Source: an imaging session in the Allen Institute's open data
# Three motor cortex cells follow a task that noise was performing

This mouse was meant to earn water by activating one neuron in its motor cortex. By the score it succeeded, collecting 219 rewards in 240 trials. But the chosen cell showed almost no activity of its own, and random flicker in its measured brightness was enough to bring the water. In effect the animal spent 45 minutes in a different experiment: a tone sounded, a spout crept closer at a pace it had little say in, and it had only to lick when the spout arrived.

Three other cells, none with any influence on the reward, followed that experiment. Two rose at the tone, climbed as the spout drew near, and fell once the tongue touched it. The third fell during licking, whether or not the spout was approaching. Over the session the tone response held, while a dip appeared during the wait and a rebound after drinking. Task-related activity in these cells thus changed within an hour, alongside the mouse's habits, with no sign that the animal controlled the device.

## The circuit and the experiment

The upper layers of motor cortex combine sensory, thalamic and frontal input and pass the result to the deeper neurons that command movement. A brain-computer interface tests how flexible this network is by making one cell, the conditioned cell, the only output that counts. In published work with this task, mice raised the activity of a conditioned layer 2/3 neuron within minutes, more than that of its neighbours, and hit rates improved over tens of trials (Daie and colleagues, 2026, preprint).

Here, 26 hand-picked cells were imaged 58 times a second, 120 µm below the surface of primary motor cortex, near the usual border of layers 1 and 2. Their signals include light from surrounding tissue. The mouse was a female of nearly five months from a line that expresses the gene-editing enzyme Cas9. The records do not name the indicator, the labelled cell type, any edited gene or the amount of earlier training. I assume that the fluorescence reports calcium.

Three minutes of rest preceded the task. Each trial began with a tone. Whenever the conditioned cell was brighter than a threshold, the spout advanced, and it had to cover 7 mm within 10 s. A lick within 2 s of arrival released water. After a 3 s pause, and once the cell had been briefly dim, the spout withdrew, starting 0.75 s before the next tone. Only licks that touched the spout were registered, and no pupil or body measurements were available. All results below come from this one session unless another source is named.

## What the field of cells seemed to be doing

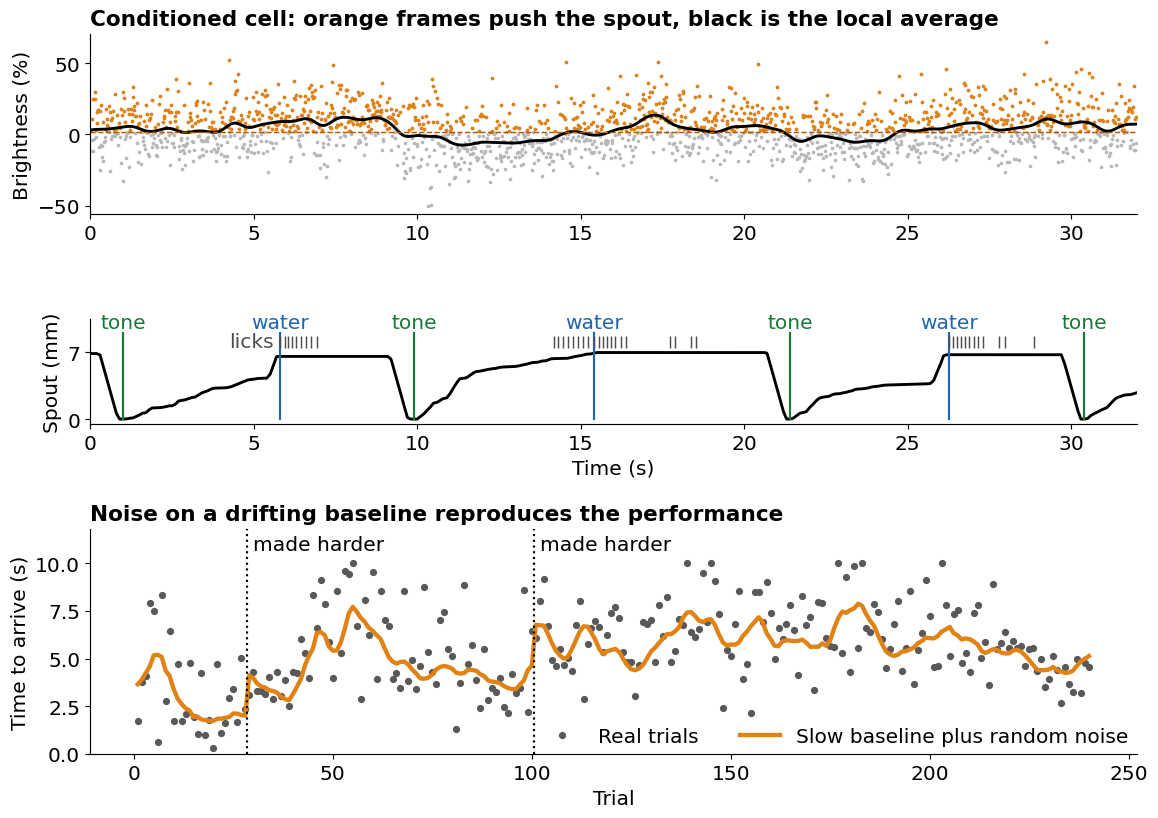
**1. The conditioned cell moved the spout mostly through noise.** Its brightness varied at random by 14% from frame to frame, as happens when few photons are collected. Its slower swings were mostly shared with other cells, and the part that belonged to it alone was about 2%. The threshold lay just 2% above its mean, so 44% of frames crossed it. Bright frames pushed the spout forward and dim frames never pulled it back, which turned noise into steady progress.

The spout arrived on 234 trials. The experimenter made the task 2.3 times harder at trial 29, and 3.3 times harder than the original at trial 101. Median travel times at the three settings were 2.6, 4.3 and 6.0 s. A simulated cell of constant brightness with the same noise gives 1.9, 4.3 and 6.1 s, and succeeds on every trial. The real cell, with its flicker smoothed away, would have delivered the spout only about 35 times.

The cell also gave no sign of knowing when a trial was under way. Allowing for image movement, it did not respond to the tone, and it was 0.7% dimmer during trials than between them.

One observation looks like learning. Median travel time fell from 3.9 s in the first ten trials to 2.1 s in trials 19 to 28, while the cell brightened by 8%. However, six cells that were sensitive to focus followed nearly the same time course (correlation 0.86), and displacement of the image predicts about half of the rise. A small, sustained increase in firing cannot be excluded, but drift is the simpler explanation.

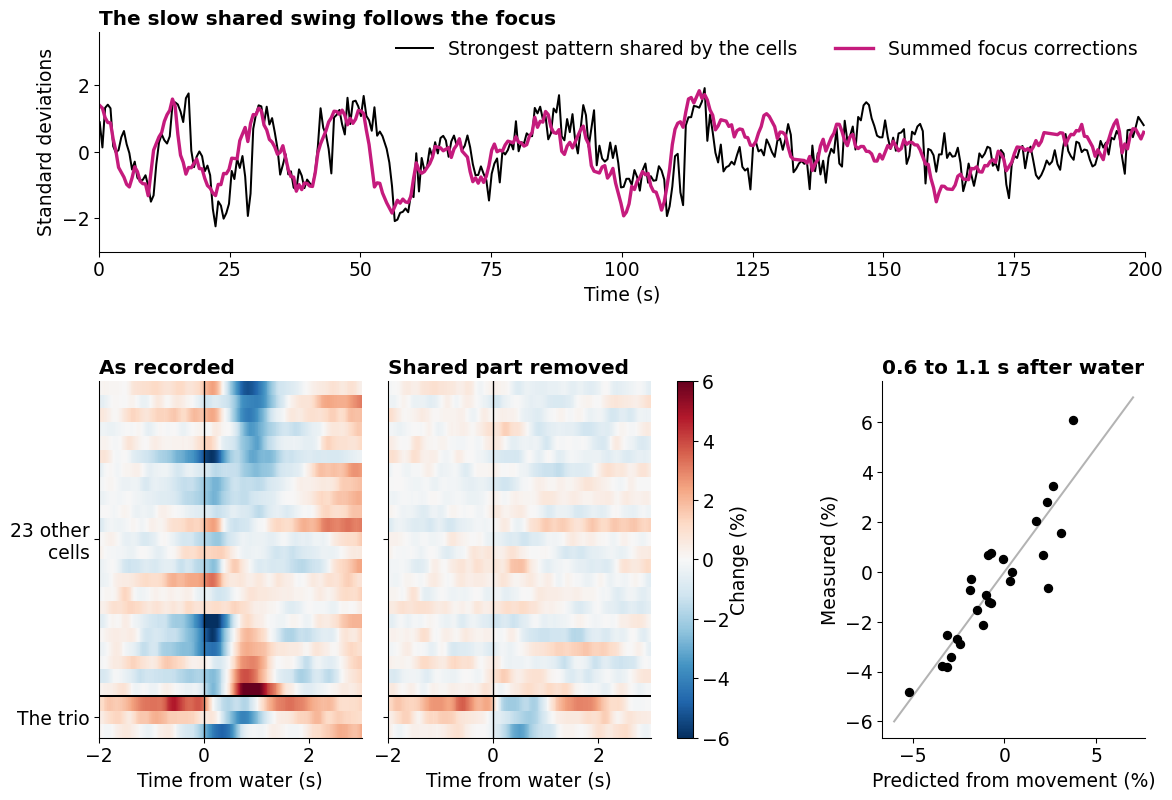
**2. Most of what the cells shared was movement of the image.** Taken at face value, 24 of the 26 cells responded around reward, typically by 3%. Some rose and some fell, in a repeatable order that resembles a neural sequence. But the brain slid sideways by roughly 2 µm when the mouse drank, and a shift of that size changed the typical cell's brightness by 3%.

Each cell's sensitivity to displacement could be measured separately, from the steps in its brightness when the microscope corrected the image position at other times. These sensitivities predicted 79% of the differences between cells 0.6 to 1.1 s after water, and accounted for 59% over the wider period around reward. The likely cause is that licking pulls the brain, and the correction, applied only twice a second, arrives late and then overshoots.

The cells also swung slowly together over tens of seconds, most brightening while a few dimmed. This pattern held 43% of the variance beyond frame noise and could pass for an arousal rhythm. It followed the microscope's accumulated focus corrections, with a correlation of 0.60 against at most 0.15 for mismatched times. Cells centred above and below a wandering focal plane would behave this way. Small shifts in depth are a known source of false activity (Ryan and colleagues, 2020).

In 23 cells, four shared patterns accounted for 81% of the variance beyond noise, and removing them left reward responses of about 1%. The following results have those patterns removed, at the cost of any true activity common to the whole field.

## Three cells with activity of their own

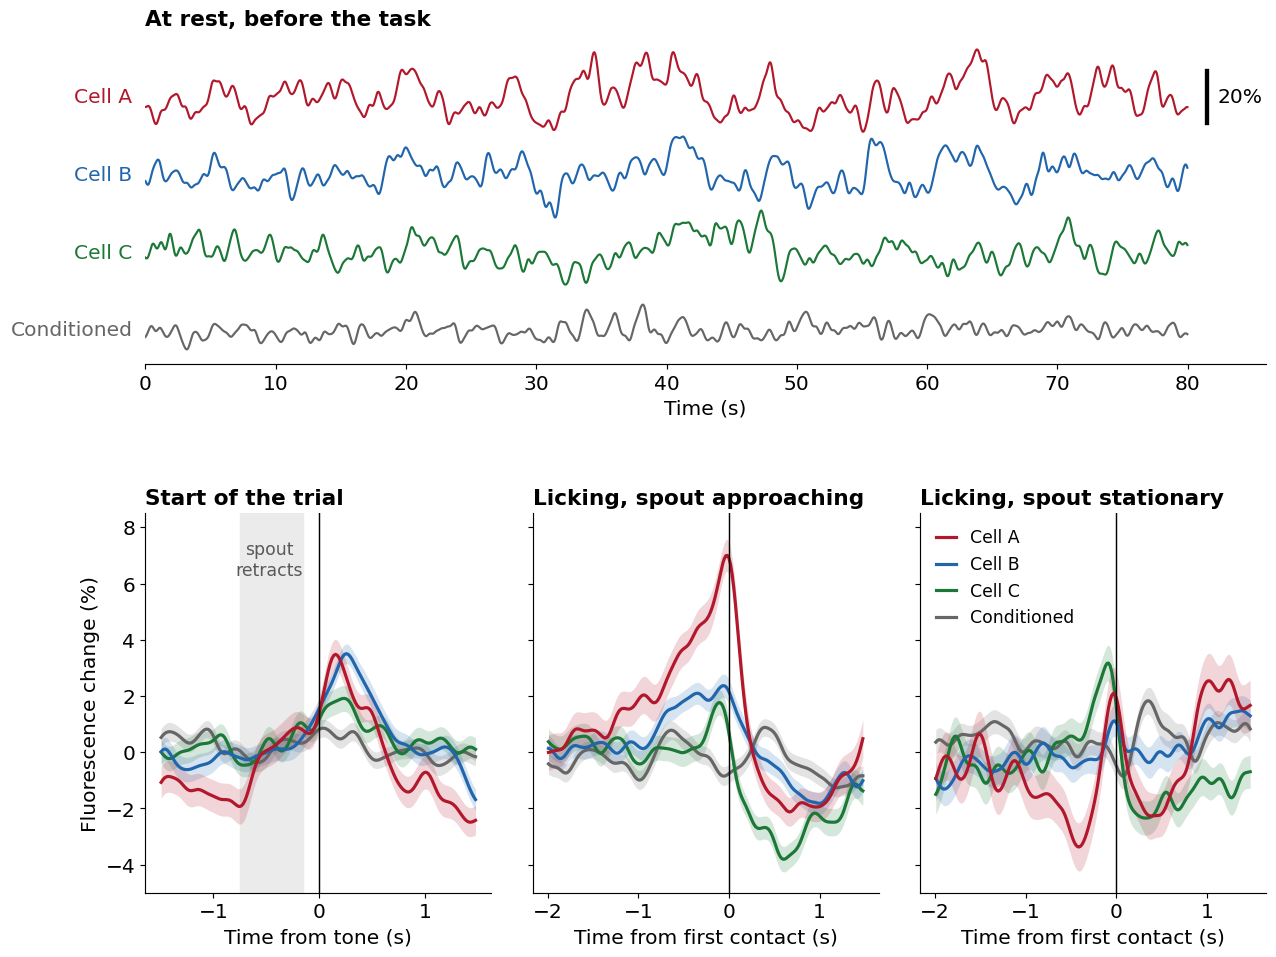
**3. Three cells fluctuated continuously, and two were coupled before the task began.** I call them A, B and C, or the trio. Their own fluctuations had standard deviations of 7.2%, 4.0% and 3.5%, against a median of 1.6% for the rest. They did not show isolated flashes on a quiet baseline. They wandered above and below their means, with fluctuations that faded in 0.7 to 0.9 s.

At rest, when the image hardly moved sideways, A and B had a correlation of 0.61, the highest of all 325 pairs. During the task it was 0.39, and it remained 0.34 once their average responses to task events were taken out. They shared no frame noise, so they are not one patch of image counted twice, and their different timing argues against two parts of one neuron. Cell C was a looser partner, correlated with A at 0.26 in the task and 0.16 at rest, and its coupling depended on how movement was corrected. During the task none of the three was coupled to the conditioned cell, with all correlations within about 0.04 of zero.

A and B probably receive a common input that is active with or without a task. Task events predicted less than a tenth of their variance, noise included. Most of what drives them went unmeasured, and whisking, posture and arousal are all candidates.

Continuous, graded calcium signals suggest cells that fire all the time and can therefore signal by slowing down. Some inhibitory interneurons do this. In layer 2/3 of sensory cortex, those expressing parvalbumin or vasoactive intestinal peptide (VIP) fire at high rates even without a stimulus (Sachidhanandam and colleagues, 2016). That the trio are interneurons is a guess based on their dynamics and shallow position.

**4. A and B marked the start of the trial within a quarter of a second.** In the half second after the tone, A rose by 3.5% and B by 3.1% above their levels before the spout withdrew. C's rise of 1.4% was marginal, and no other cell rose reliably. A peaked at 0.14 s and B at 0.24 s, a lead of 0.10 s with a 95% interval of 0.05 to 0.17 s. The response had largely gone by 0.8 s.

It was not an after-effect of licking the spout. On 111 trials with no recent tongue contact, the trio's mean response was 2.8%, the same as over all trials. The peaks also come too early for a change in blood flow to be a likely cause.

The tone may not be the only trigger, because nearly half of A's rise came while the spout was still withdrawing. A brief alerting input, driven by sound or by the moving spout, would explain both steps. So would a startle or a lick at the air, which would have gone unseen with the spout out of reach. The lead of A over B need not mean that A drives B, since cells can differ in how quickly their calcium follows their firing.

**5. All three peaked as licking began, but A and B responded mainly when the spout was approaching.** The mouse anticipated the water. On 79% of rewarded trials it touched the spout before the spout had finished its travel, and over all rewarded trials the median lead was 0.4 s.

Cell A climbed for more than a second before that first contact, gaining 5.8%. B gained 2.1%, and C showed only a brief late peak. All three reached their maximum within about a tenth of a second before contact. They then dropped below their means as the mouse went on licking nearly seven times a second. From just before contact to 0.3 to 0.9 s afterwards, A fell by 7.8%, B by 2.9% and C by 4.8%. The trio fell on 86% of 195 trials.

Because licking moves the brain, this result is the one most exposed to artefact. The falls in A and C were about as large with either of two different movement corrections as with none. B's is less secure, shrinking from 3.8% to as little as 2.2%, about the size of the changes left in a few other cells.

Water was not required. In 68 bouts that began during the approach and brought no water for at least a second, A fell by 5.0%, B by 3.9% and C by 2.7%. But licking alone separated the cells. In 109 unrewarded bouts at a stationary spout, mostly early in the session, C peaked and fell as much as ever, by 5.0%. A and B showed no slow climb and fell by only 1.6% and 0.4%, though A still gave a brief peak at contact.

C therefore seems to follow licking itself, while A and B reflect the lead-up to an expected drink. A plausible mechanism is a preparatory input that builds during the approach and is withdrawn, or overtaken by inhibition, once rhythmic licking is running. The climb could also accompany licks that fell short. In mouse premotor cortex, fast-spiking interneurons fire earlier than pyramidal cells before licking (Giordano and colleagues, 2023), but they also fire for longer, unlike the trio. Most VIP cells are rapidly excited by reward during early learning (Szadai and colleagues, 2022), whereas the trio dipped when water came. Neither class is a clean match.

## What changed over 45 minutes

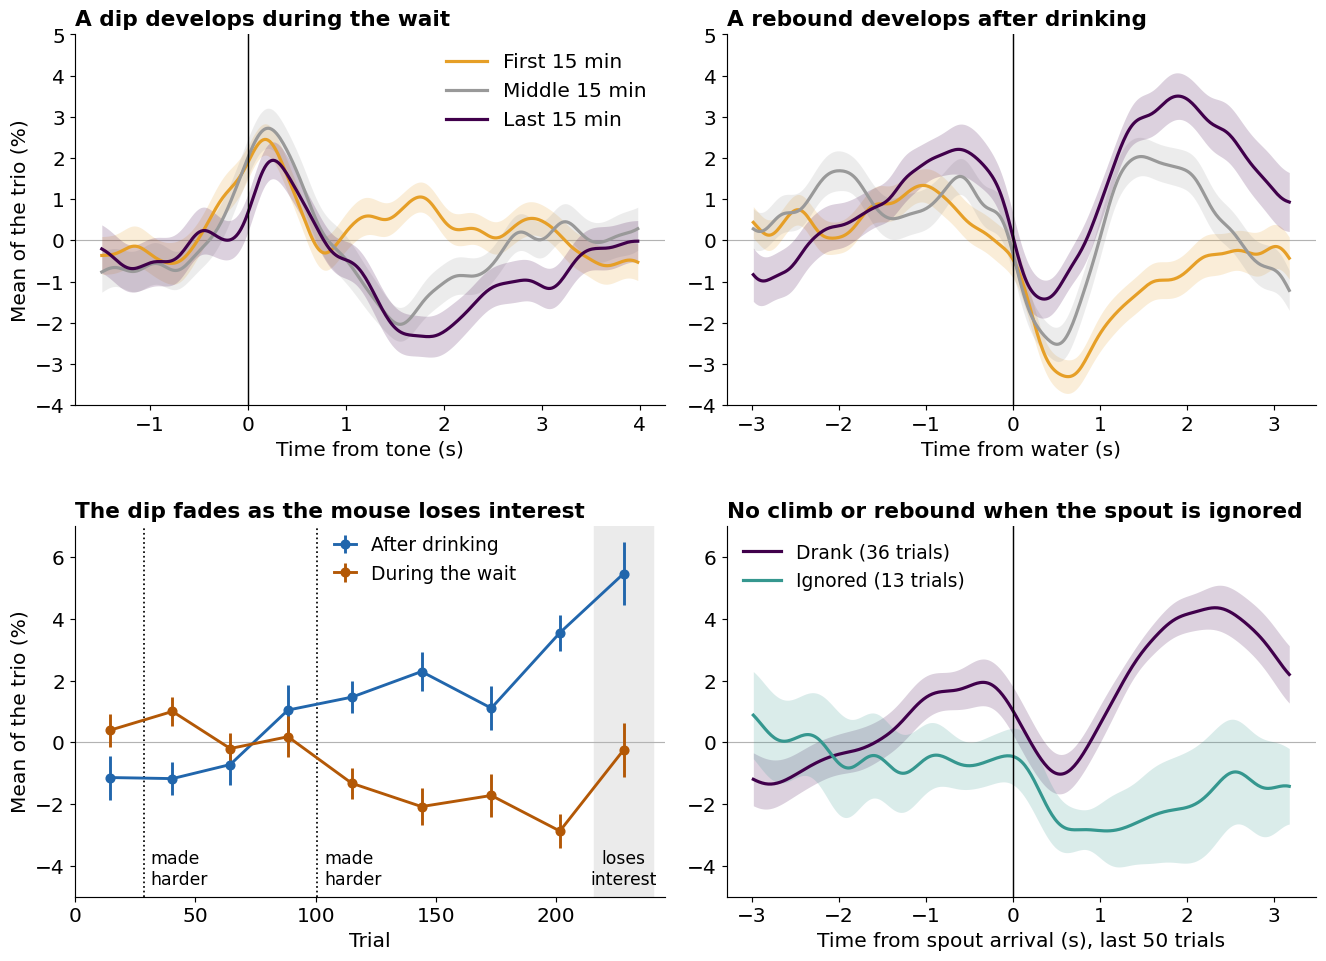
**6. A dip appeared during the wait and a rebound after drinking, while the tone response held.** In the first 15 minutes, the trio stayed near its running mean (+0.5%) during the wait, 1 to 2.5 s after the tone. In the next two periods it sat 1.3% and 1.7% below. After drinking, 1.2 to 2.5 s from the water, it went the other way, from 0.8% below to 1.6% and then 3.0% above. Both changes were highly reliable across trials (p < 0.0001), and A and B carried most of them. The climb before the first lick grew too, from 1.2% to 4.0%.

The tone response in the same three periods was 2.8%, 3.0% and 2.4%, with no reliable change. The overall fluctuations of A and B grew by about a third, but a general increase in responsiveness could not have turned the low after drinking into a high.

The mouse changed as well. It always gave about six licks in the first 1.2 s after water, but extra licks in the following two seconds fell from 4.1 to 0.4. Since the trio is low during licking, the rebound might simply have been uncovered as those licks disappeared. That is not the whole explanation. On trials with no licks in the rebound period, the trio was still 1.5% below its mean early in the session and 3.1% above it late. The waiting dip likewise developed among long trials with no early contact.

The dip did not last. It was absent over the first 100 trials, averaged 2.0% after the task reached its hardest setting, and faded to 0.3% in the last 25 trials as the mouse lost interest.

One possibility is that the circuit absorbed the timing of the task, becoming quiet when the spout was predictably far away and active when it was nearly in reach. There is a precedent: mice trained to delay a lick acquire a brief suppression in the tongue and jaw area of motor cortex, which helps them withhold it (Esmaeili and colleagues, 2021). But here the trials also lengthened and the mouse presumably grew less thirsty. A new habit of holding still during the wait and fidgeting after the drink would produce the same traces. The change is well supported, but calling it learning would be a guess.

**7. When the mouse ignored the spout, the climb and the rebound were absent.** On 13 of the last 25 trials the spout arrived and the mouse did not lick in time, presumably because it had drunk enough. The device went on succeeding without it, which allows nearly the same approach to be compared with and without a drink.

Within the last 50 trials, the climb from the wait to the spout's arrival was 3.8% on 36 trials that ended in a drink and −0.7% on the 13 ignored ones (p = 0.004). About half of that difference came from the missing dip during the wait. After arrival, the trio rebounded to 3.5% above its mean following a drink and lay 1.9% below it otherwise (p < 0.01). Within just the last 25 trials, the difference in rebound held and the difference in the climb was borderline.

The trio still rose at the start of ignored trials, by 3.2% against 2.1% on the others. But most of that rise came before the tone, as the spout withdrew, and a response to the tone itself could not be resolved.

An approaching spout was therefore not enough to make the cells climb. They may combine two inputs: a fast one that reports the start of the trial regardless of appetite, and a slower one tied to acting and consuming. With so few ignored trials, this division is tentative.

## The quiet majority

**8. The other cells grew brighter while showing very little activity.** Only two produced clear isolated events, 18 and 12 of them in 45 minutes. These were rises of 20 to 24% lasting a few tenths of a second, and each cell had at most one comparable downward event. They probably reflect occasional bursts of spikes. Smaller events would have been lost in the noise, so the remaining cells cannot be called silent.

Meanwhile 21 of the 26 cells brightened by more than 10% between the first and last three minutes of the task. The median gain was 36% and the largest 68%. Their noise grew as expected for more photons, which argues against drift in the detector, and the gains did not match each cell's sensitivity to focus. Light-induced change in the fluorescent protein, a clearing optical path and slowly rising resting calcium are all possible. The conditioned cell gained only 7%. Had it brightened like a typical neighbour, the mouse would have appeared to master the task.

Bright, steady fluorescence with little modulation could mean that much of the light came from something insensitive to calcium, or that these cells fire too steadily to produce large transients. Nothing here ties it to gene editing. The firmest biological result is the small group that did speak: a coupled pair that marked the start of the trial and the lead-up to a drink, and a looser partner that followed licking, while the cell wired to the reward signalled none of these.

